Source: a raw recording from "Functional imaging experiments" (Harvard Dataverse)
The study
27 tethered flies, each with one mushroom body output neuron type labelled (MBON03, MBON04 or MBON22), were imaged in five 5-minute trials: alone, before, during, and 1 h and 2 h after a second fly entered. Housing is inferred from file labels.

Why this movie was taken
It is trial 2 of 5 for one group-housed adult female, head-fixed on an air-supported ball, with the second fly in a waiting room, out of sight. The alone trial is this fly's control. MBON22 (MBON-calyx) neurites express GCaMP6s and tdTomato. Three panels show one field: top, green, GCaMP6s (calcium); middle, GCaMP6s dF/F, black (0 or less) through purple and orange to pale yellow (2 or more), with F0 each pixel's 20th percentile and dim pixels damped; bottom, magenta, calcium-insensitive tdTomato. Single-plane two-photon; 300 frames, 1 s apart, each the mean of 8 raw frames; 0.386 µm/pixel; orientation unknown. There is no timed stimulus and walking is not shown. Images are rigidly aligned and smoothed, with edges filled by reflection; focal drift, deformation and bleaching are uncorrected, so changes shared with tdTomato may not be calcium. The authors excluded the first minute because scan onset appeared to affect fluorescence.

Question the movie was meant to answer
Does calcium in MBON22 neurites vary during this trial, where and when, and is any variation separable from changes in tdTomato?

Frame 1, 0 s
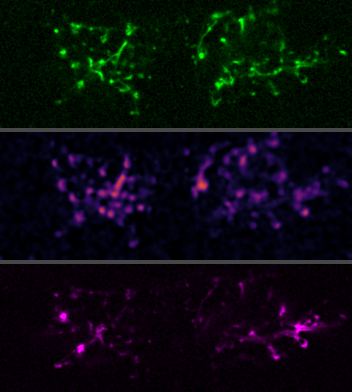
MBON22 is a mushroom body output neuron whose dendrites lie in the calyx, the neuropil where Kenyon cells receive projection-neuron input, mainly olfactory. From other work, MBON22 collects Kenyon cell output there, and its excitation should raise calcium through voltage-gated channels and receptors, brightening GCaMP6s over about a second. This trial asks how calcium varies while a second fly waits out of sight. Ongoing brain state, self-motion or faint odour could all contribute, but none is measured here.

The section cuts two sparse, beaded arbors separated by a nearly empty gap, probably the calyces of the two hemispheres, though orientation is unknown. Their varicosities and short branches are probably synaptic sites. GCaMP6s dF/F already sits above its low-percentile baseline through most of both arbors, strongest along an oblique branch of one and in a bulb at the end of a curved process facing the gap in the other. tdTomato is instead brightest in two swellings and a thick branching neurite, so the hottest dF/F sites are not simply the most tdTomato-rich ones. Still, one frame cannot separate calcium from a slightly different focal plane, and widespread elevation at scan onset may be the artefact that led the authors to exclude this minute.

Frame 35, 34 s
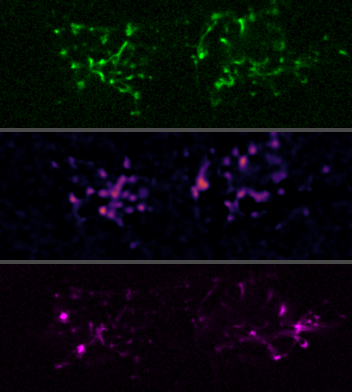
MBON22's calcium signal falls in both arbors over about five seconds, from 29 to 34 s, mainly in the neurites rich in tdTomato. The thick branching neurite farthest from the gap, with its terminal loop, loses most of its dF/F, and so do the two tdTomato-rich swellings of the other arbor. The curved process and its bulb stay high, as do many beads near the oblique branch. Earlier, the loop and several beads flared between 3 and 10 s. At 11 s the thick neurite was relatively strong while much of the rest was weaker, before a steadier pattern from 17 to 28 s.

GCaMP6s in the two swellings drops by more than 40% while their tdTomato drops by less than 10%, so loss of focus cannot explain it there. Calcium probably fell, perhaps through less input. The thick neurite is less clear: its tdTomato also falls by about a third, as the loop and nearby beads change shape, so a small focal shift adds to its loss. This is still the excluded minute, so recovery from scan onset could also contribute, and the drop is provisional.

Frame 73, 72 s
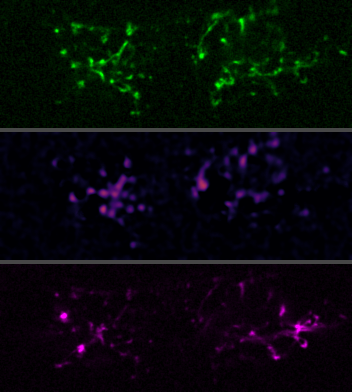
MBON22's tissue probably shifts slightly in depth between 34 and 51 s, so the shared dF/F pulse is mostly newly sampled membrane. dF/F builds along the oblique branch and its neighbouring beads, with smaller rises in the curved process and bulb. It is hottest at 48 s, stays high to 51 s, then drops abruptly. tdTomato in the oblique branch rises in the same proportion as its GCaMP6s, about 18% by 49 s, while the star-shaped branch point dims in tdTomato and the outer branches sharpen. Matching changes in both reporters do not require calcium.

The tdTomato-rich swellings do not join this pulse. After a small rise near 43 s, their GCaMP6s sinks to its lowest around 52 s, with steady tdTomato. From 53 to 70 s it climbs by about 40 to 50% and the outer thick neurite recovers too, again with little tdTomato change, before falling back by 72 s. This slow recovery, shared by both arbors, is the better calcium candidate, perhaps from varying Kenyon cell input or brain state. Much of it still lies in the excluded minute.

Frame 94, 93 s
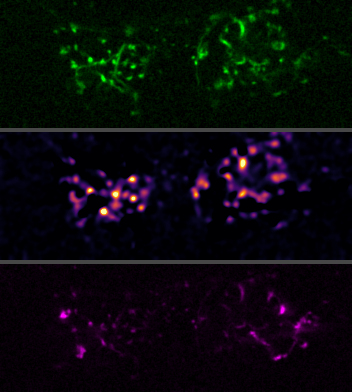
MBON22's tissue probably moves through the optical section within about one second, just before the 93 s frame, so the strong dF/F flare cannot be read as a calcium burst. Both arbors are redrawn in GCaMP6s and tdTomato alike: the oblique branch gives way to differently angled branches and new beads, while a crescent process and ring stand out in the other arbor. tdTomato's thick neurite breaks into fragments, its star-shaped branch point largely disappears and the compact swellings become irregular. Neurites cannot remodel this way within a second. Bright processes entering pixels with a low F0 raise dF/F without any calcium change. The upper swelling, whose tdTomato drops by less than a tenth, shows no GCaMP6s rise across the jump, so a calcium rise at this instant is unlikely. A body movement may have displaced the brain, but is not shown.

Before this, the plane is nearly stable. From about 80 to 84 s GCaMP6s rises in both arbors, by 36 to 41% in the two swellings and strongly in the thick neurite and its loop, while tdTomato barely changes. That five-second pulse is a good calcium candidate, perhaps from a brief increase in Kenyon cell drive.

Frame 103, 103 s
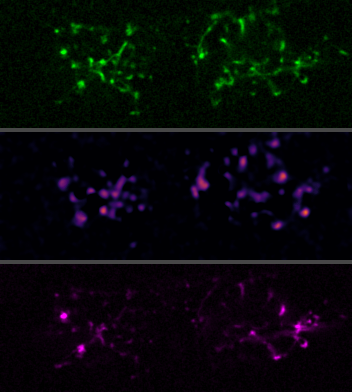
MBON22's calcium probably rises in both arbors from 95 to 97 s, after the tissue has partly sprung back, and stays raised to 101 s. The displacement reverses only in part: by 95 s tdTomato again shows the star-shaped branch point faintly, and the oblique branch and compact swellings return, but the section remains nearer the 93 s depth until about 102 s. This supports a passing brain movement rather than any remodelling, and explains why the sharpest 93 s hotspots fade first.

Within that view, GCaMP6s climbs by 44 to 48% in both swellings and the outer thick neurite between 95 and 97 s, while their tdTomato changes by less than 5%. The loop brightens too. The rise follows the jump by about two seconds, so movement and drive may be linked: in other flies, walking raises activity across much of the brain (PMC10168698). Walking is not shown here.

At 102 s GCaMP6s falls by about 12 to 15% in the swellings with steady tdTomato, so calcium probably eases on both sides without returning to its earlier level. dF/F also falls along the oblique branch by 103 s, but its tdTomato falls too, so that loss is partly sampling.

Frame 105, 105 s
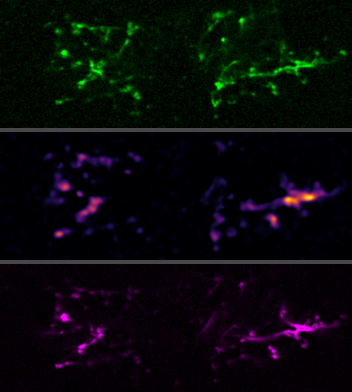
MBON22's arbors probably shift through the optical section again, so the strong dF/F rise along the thick neurite is mostly a change in which membrane is sampled, not a local calcium burst. From 103 to 105 s, tdTomato in that neurite turns from a patchy strand into a bright, continuous branch, and dF/F rises along the same path: in its outer part both reporters roughly double. Meanwhile its terminal loop fades, and the curved process's bulb and the beads above the neurite drop out. In the other arbor the oblique branch dims while the lower swelling extends toward the star-shaped branch point.

The change is stepwise, with an intermediate view at 104 s. Unlike at 93 s, when the thick neurite fragmented, it now comes into fuller view, so the brain has perhaps moved the opposite way in depth. Body movement could cause this, but is not shown. Relative to tdTomato, GCaMP6s in the swellings and thick neurite changes little, so calcium probably stays at the moderately raised level it had at 103 s.

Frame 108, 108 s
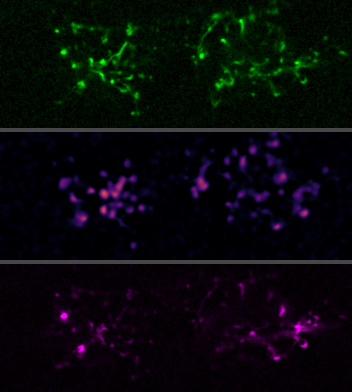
MBON22's tissue probably moves back through the optical section, so the loss of the thick-neurite hotspot does not mean calcium was cleared there. The displaced view holds through 106 s, with its hottest dF/F along the continuous tdTomato branch. By 107 s that branch is thinner and its loop is returning in both GCaMP6s and tdTomato, while dF/F falls there. From 105 to 108 s both reporters fall by about half in the outer thick neurite. Such a matched reversal supports passing brain movement over a local calcium burst.

By 108 s the compact swellings, oblique branch and curved process with its bulb are clear again, and dF/F rises in many beads on both sides. tdTomato rises in the oblique branch and bulb as well, so these gains are mostly sampling. The upper swelling loses GCaMP6s and tdTomato in equal proportion, which suggests that calcium stays roughly steady. tdTomato still changes from 107 to 108 s, the thick neurite fading and its outer branches and loop sharpening, so the section has perhaps passed its usual depth toward the 93 s view.

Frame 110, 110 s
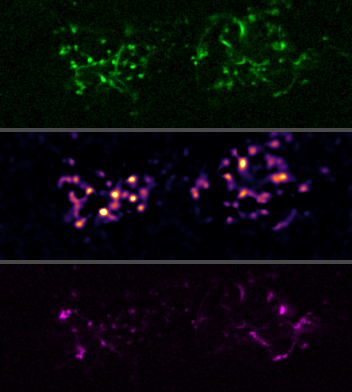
MBON22's tissue keeps moving past its usual depth, supporting the suspected overshoot toward the 93 s view and making most of this strong dF/F rise a sampling effect. Between 108 and 110 s tdTomato loses the star-shaped branch point, the compact swellings become irregular, and the thick neurite breaks up as its loop fades. The crescent process again stands out in GCaMP6s, and the hottest dF/F beads in the other arbor match small tdTomato spots that sharpen as they enter the plane. The move is graded, with 109 s intermediate, and its return to a similar arrangement suggests that the brain is displaced elastically along a repeatable path, perhaps by body movement.

A shared calcium rise is unlikely. The upper swelling, whose tdTomato hardly changes, loses a little GCaMP6s from 108 to 110 s while the beads flare. The crescent does gain GCaMP6s with little tdTomato change, but its tdTomato is faint and it brightens whenever this depth is sampled, so a local calcium contribution there remains uncertain.

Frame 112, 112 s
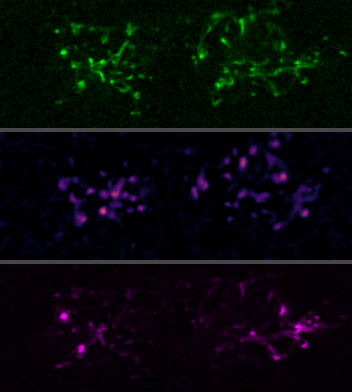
MBON22's arbors spring back toward their usual depth, so the broad dF/F fall is mostly a return of the normally sampled membrane, not a sudden clearance of calcium. The displaced view holds almost unchanged from 110 to 111 s, with hot beads and the crescent steady while tdTomato is also steady, showing no clear calcium decay in that plane. By 112 s tdTomato regains the compact swellings, star-shaped branch point, connected thick neurite and its loop, and dF/F drops in many beads of both arbors. One second is also short for GCaMP6s to lose so much signal.

The thick neurite is back in both reporters yet low in dF/F. Only part of it is in the section, and F0 reflects fuller views, so low dF/F need not mean baseline calcium. Relative to tdTomato, GCaMP6s there and in the swellings is still above its level just before the 93 s jump, so calcium probably remains raised. Weaker dF/F persists in the crescent and several of the same beads, perhaps because the return is incomplete or this averaged frame mixes both positions.

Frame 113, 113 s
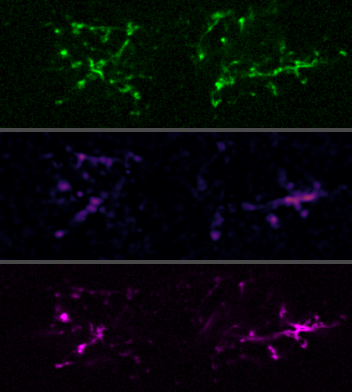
MBON22's arbors do not settle at their usual depth but carry on past it, so the dF/F pattern again mostly reports which membrane is in the section. In one second the arrangement comes to resemble that at 105 s: the thick neurite becomes a brighter, continuous tdTomato branch with dF/F rising along it, while the branch to its terminal loop breaks into a fragment. In the other arbor, tdTomato strengthens between the lower swelling and the star-shaped branch point, and an outer process sharpens in both GCaMP6s and tdTomato; dF/F rises in both places.

The crescent, the bulb and most hot beads lose dF/F as their membrane leaves the plane, so this loss cannot show calcium clearing. The 112 s view was thus probably a passing position rather than a return to rest. Swinging between the two displaced views fits a brain moving repeatedly along one path, perhaps with body movement. In the thick neurite tdTomato rises more than GCaMP6s, and in the swellings GCaMP6s falls slightly as tdTomato rises, so calcium may be starting to fall on both sides, though one second is not enough to be sure.

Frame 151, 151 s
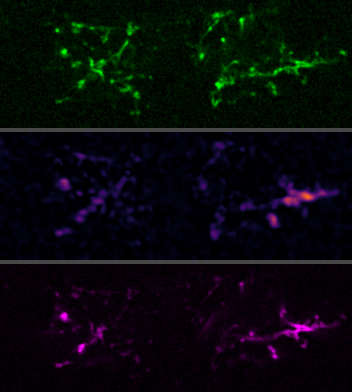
MBON22's calcium probably falls, rises, falls and rises again in both arbors while the tissue rests near its displaced depth. tdTomato keeps the continuous thick neurite and swellings for most of 113 to 151 s, apart from brief returns toward the earlier view around 124, 128 and 149 s, so the 113 s position was a new rest, not one end of a continuing swing.

From 113 to 119 s GCaMP6s falls by about 30% in both swellings while their tdTomato stays level, completing the decline from the raised state after the 93 s jump. It recovers by 126 to 136 s, drops within one or two seconds near 138 s, stays low to 147 s and climbs again by 149 s. The outer thick neurite of the other arbor follows each turn. Shared changes without matching tdTomato suggest real calcium, perhaps through varying Kenyon cell drive or brain state.

The oblique branch and beaded process do not follow: their two reporters change together, so their dF/F mainly reports depth. By 151 s the thick neurite and upper swelling are strong while the beaded process is low, as expected if only the first two carry the calcium change.

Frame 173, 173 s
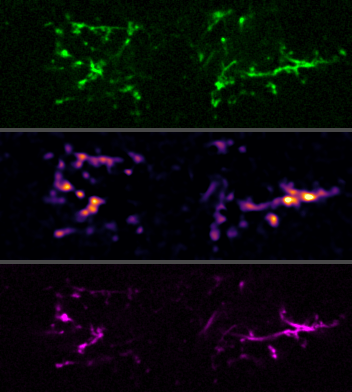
MBON22's calcium probably rises twice in both arbors, peaking at 153 to 155 s and again near 173 s, while depth shifts alter which other neurites are seen. At 154 s GCaMP6s in the upper swelling is about 25% above 151 s, with tdTomato only slightly higher, and the lower swelling and outer thick neurite peak with it. From 156 to 159 s all of them fall, then hover at an intermediate level, with a brief plane shift near 164 s. From 168 to 172 s GCaMP6s in the outer thick neurite gains nearly 30% for a 5% gain in tdTomato, and the swellings rise too. Pulses lasting a few seconds, shared by both sides, fit varying Kenyon cell drive or brain state.

Depth contributes elsewhere. At 155 s and again by 173 s the straight process sharpens in tdTomato and the oblique branch loses dF/F. By 173 s tdTomato joins the lower swelling to the star-shaped branch point and fills in the thick neurite's inner segment, so part of the rising dF/F at those sites is newly sampled membrane. Movement and drive may rise together, perhaps with walking, which is not shown.

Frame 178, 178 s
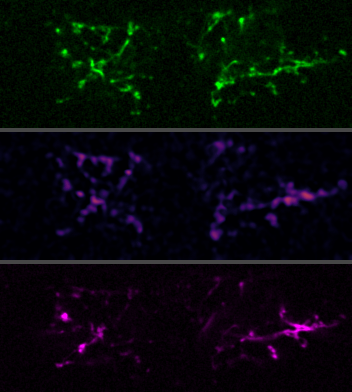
MBON22's calcium probably declines in both arbors from 173 to 177 s, before a depth shift lowers the signal further at 178 s. In the first phase, dF/F fades unevenly in the outer thick neurite, the upper swelling and the star-shaped branch point, with most of the loss by 175 s, while tdTomato keeps nearly the same arrangement. A decline over seconds, shared by both sides, suits waning Kenyon cell drive or a change in brain state more than GCaMP6s decay alone. The straight process dims slightly in tdTomato at 175 s, so slight depth drift may contribute.

The last second is different: the oblique branch re-enters the section, the straight process fades, and tdTomato thins between the lower swelling and branch point and along the thick neurite's inner segment. The sudden dF/F loss there is therefore mostly sampling. The outer thick neurite stays bright in tdTomato yet ends far below its 173 s level, strengthening the case that calcium contributed to that peak.

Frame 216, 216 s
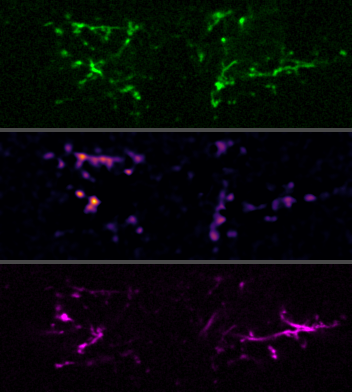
MBON22's calcium probably falls to a long quiet level in both arbors, lasting from about 185 s to the end of this interval. From 178 to 192 s GCaMP6s falls by about half in the outer thick neurite and in both swellings, while their tdTomato falls by less than 7%. It stays low through 216 s, although the section shifts repeatedly. This extends the decline that began at 173 s, is the most sustained low of the trial so far, and fits weaker Kenyon cell drive or a quieter brain state. The oblique branch and curved process keep their GCaMP6s through the fall, so general bleaching is an unlikely cause.

From 203 to 210 s dF/F rises in the star-shaped branch point and the beaded process, then holds to 216 s. The oblique branch and curved process fade as tdTomato sharpens in the straight process, the beaded process and the link from lower swelling to branch point. These hotspots are therefore probably newly sampled membrane. This tdTomato view resembles 173 s, yet the thick neurite and swellings remain far dimmer in GCaMP6s than they were then, strong evidence that calcium, not depth, set their earlier peak.

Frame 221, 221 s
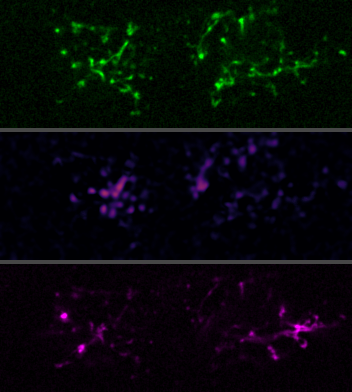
MBON22's calcium probably stays at its quiet level from 216 to 220 s, before the tissue shifts abruptly in depth at 221 s. dF/F weakens in the star-shaped branch point and the beaded process with a small rebound at 219 s, but both turns match small tdTomato shifts, so they reflect depth. GCaMP6s in the upper swelling and outer thick neurite ends almost where it began.

The last second is mostly sampling. The oblique branch, curved process and bulb return, while the straight process fades. tdTomato's swellings become compact, its link to the branch point breaks up, and the thick neurite's inner segment thins as its loop reappears. The brain has probably returned toward its earlier depth, perhaps through body movement. Moderate dF/F in the returning branches need not mean new calcium entry: membrane long out of plane would have a low F0. The lower swelling is the exception: its GCaMP6s rises by about 30% in this second while its tdTomato stays level. Calcium may be starting to recover, though one frame cannot establish it.

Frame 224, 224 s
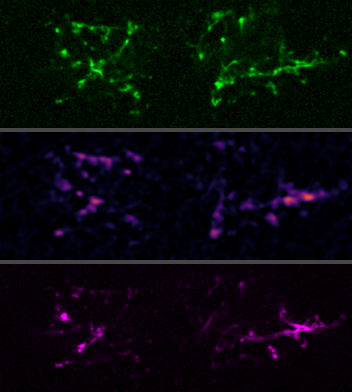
MBON22's calcium probably rises in both arbors, ending the quiet period, while the tissue drifts back through the optical section over about three seconds. From 221 to 224 s GCaMP6s climbs by about 75 to 85% in the upper swelling and outer thick neurite, where tdTomato gains only about 15 to 20%. The lower swelling rises by about 30% with no gain in tdTomato. The thick neurite's dF/F is climbing at 222 s, strong by 223 s and hotter at 224 s than at 216 s, despite a broadly similar plane. Renewed Kenyon cell drive could explain a rise on both sides, and it begins with or just after the depth jump, so movement and drive may be linked.

The other changes are sampling. The oblique branch, curved process and bulb lose dF/F step by step, while the star-shaped branch point and the beaded process meeting the oblique branch's outer tip gain it. By 224 s tdTomato again links the lower swelling to the branch point and sharpens the straight process, so the 221 s view was only brief.

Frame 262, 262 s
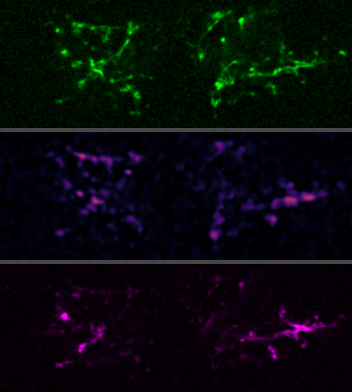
MBON22's calcium probably rises and falls in both arbors while the tissue stays mostly near one depth. GCaMP6s in the outer thick neurite and the swellings rises until about 229 s and sinks by 231 to 238 s. It then climbs within about three seconds to a plateau from 241 to 253 s, steps down at 254 s and fades toward 262 s. The small beaded branch beneath the thick neurite follows. In the upper swelling GCaMP6s on the plateau is about 45% above 236 s, while tdTomato there changes by only a few percent, so the pulse is more likely calcium than most earlier flares. A plateau of about twelve seconds suits a sustained change in Kenyon cell drive or brain state better than one brief input.

Depth still contributes elsewhere. At 243 s the beaded process at the oblique branch's outer tip fades in both reporters, a small shift, but the upper swelling brightens without a tdTomato gain. By 262 s the straight process is more diffuse in tdTomato and the curved process gains dF/F. The star-shaped branch point varies only slightly in GCaMP6s, so it adds little evidence.

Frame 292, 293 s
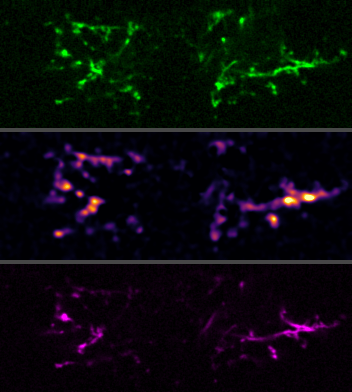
MBON22's calcium probably falls and then rises in steps toward the end of the trial, in both arbors. GCaMP6s in the outer thick neurite and both swellings reaches a low near 269 s, completing the previous decline, then jumps by 272 s, up by more than half in the upper swelling while its tdTomato is unchanged. The oblique branch and curved process briefly gain dF/F and the beaded process loses it, so a small depth shift accompanies the jump without explaining it; movement and drive may be linked.

After a level stretch to 281 s the signal peaks near 285 s, dips by about 15% at 288 to 290 s and peaks again at 293 s, when the outer thick neurite is near-maximal and the small beaded branch beneath it and both swellings are hot. tdTomato in these structures barely changes, favouring shared calcium, perhaps from stronger Kenyon cell drive or arousal. The straight process sharpens in tdTomato and the oblique branch fades in GCaMP6s, so slow depth drift adds to dF/F at other sites, including the star-shaped branch point, whose total GCaMP6s rises far less.

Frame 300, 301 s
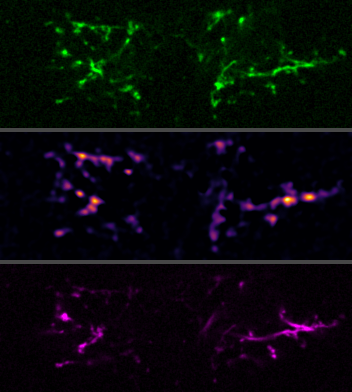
MBON22's calcium probably falls in both arbors from 294 to 298 s, then steadies. The outer thick neurite drops from near-maximal dF/F to clearly weaker, with the small beaded branch beneath it, and the upper swelling, star-shaped branch point and outer process weaken in the other arbor. tdTomato barely changes in these structures, so a shared fall in calcium is likely. A decline over about four seconds suits waning Kenyon cell drive or arousal, slower than GCaMP6s decay alone. The thick neurite regains a little by 300 to 301 s, but the upper swelling does not.

The beaded process stays hot, the oblique branch strengthens slightly in GCaMP6s and the straight process softens in tdTomato, so slight depth drift probably exaggerates the fall. Across the trial, the slow pulses in stable views are the best calcium candidates, while the abrupt flares mostly track movement. Nothing here links either to the hidden fly.

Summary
MBON22 dendrites in the calyx collect Kenyon cell output (PMC6063995), and GCaMP6s should follow the resulting calcium. Each of two sparse, beaded arbors, probably one per hemisphere, contains two kinds of neurite. tdTomato-rich ones (the two swellings, the outer thick neurite and the small branch beneath it) fluctuate in GCaMP6s together on both sides. GCaMP6s-rich, tdTomato-poor ones (the oblique branch, curved process, bulb and beaded process) change mainly when the section shifts in depth.

In the excluded first minute, the tdTomato-rich set dimmed from 29 to 34 s; the pulse elsewhere peaking at 48 s was a depth shift. From 93 to 113 s the brain swung between two displaced views, then rested mainly near or beyond the 113 s depth, with a brief return at 221 s. Relative to tdTomato, calcium probably rose at 80 to 84 s and 95 to 101 s, fell by 119 s, pulsed at 126 to 136, 153 to 155 and 173 s, stayed low from about 185 to 220 s, was high from 241 to 253 s, and peaked near 285 and 293 s before falling by 298 s.

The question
Yes, for the tdTomato-rich neurites. Their GCaMP6s relative to tdTomato varies about threefold after 114 s and does not track depth. The clearest cases are the fall from 173 s to the 185 to 220 s low, the rise from 221 s, the 241 to 253 s plateau and the 269 to 298 s rise and fall. In tdTomato-poor neurites, both reporters mostly change together, so the flares at 93, 105 and 110 s and most of the 221 s pattern are sampling. Pixels that membrane enters only at some depths have a low F0, so dF/F size is unreliable. Nothing links the changes to the hidden fly: in this fly's alone trial the same neurites also fluctuate together, somewhat less strongly.

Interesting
1. The tdTomato-rich neurites of the two arbors fluctuate almost identically (correlation 0.99 after 114 s, no lag at 1 s resolution). MBON22 is one cell per hemisphere with dendrites in the calyx (PMC4273437), so shared drive or brain state could coordinate the pair, or these neurites could belong to one bilateral cell. Confidence is high in the synchrony, low in the cause. Single-cell labelling, and imaging with Kenyon cell output blocked, would test this.

2. The tissue revisits similar displaced views (93 and 110 s; 105 and 113 s), suggesting elastic movement along a repeatable path, and calcium rises about two seconds after the first jump and again with the 221 s jump. Walking raises activity across the fly brain (PMC10168698), so a movement-linked state is possible. Confidence is high for displacement, low for its cause. Synchronised ball tracking and video of the proboscis and abdomen would test it.

3. Only the tdTomato-rich neurites share the calcium fluctuations; intermingled GCaMP6s-rich, tdTomato-poor ones do not. The same division appears in this fly's alone and second-fly trials. They may be different cells or compartments, or the bright neurites may have indicator that responds poorly. Confidence is high in the pattern, low in the explanation. Stochastic labelling would separate cells, and ionomycin with high calcium would test the indicator.

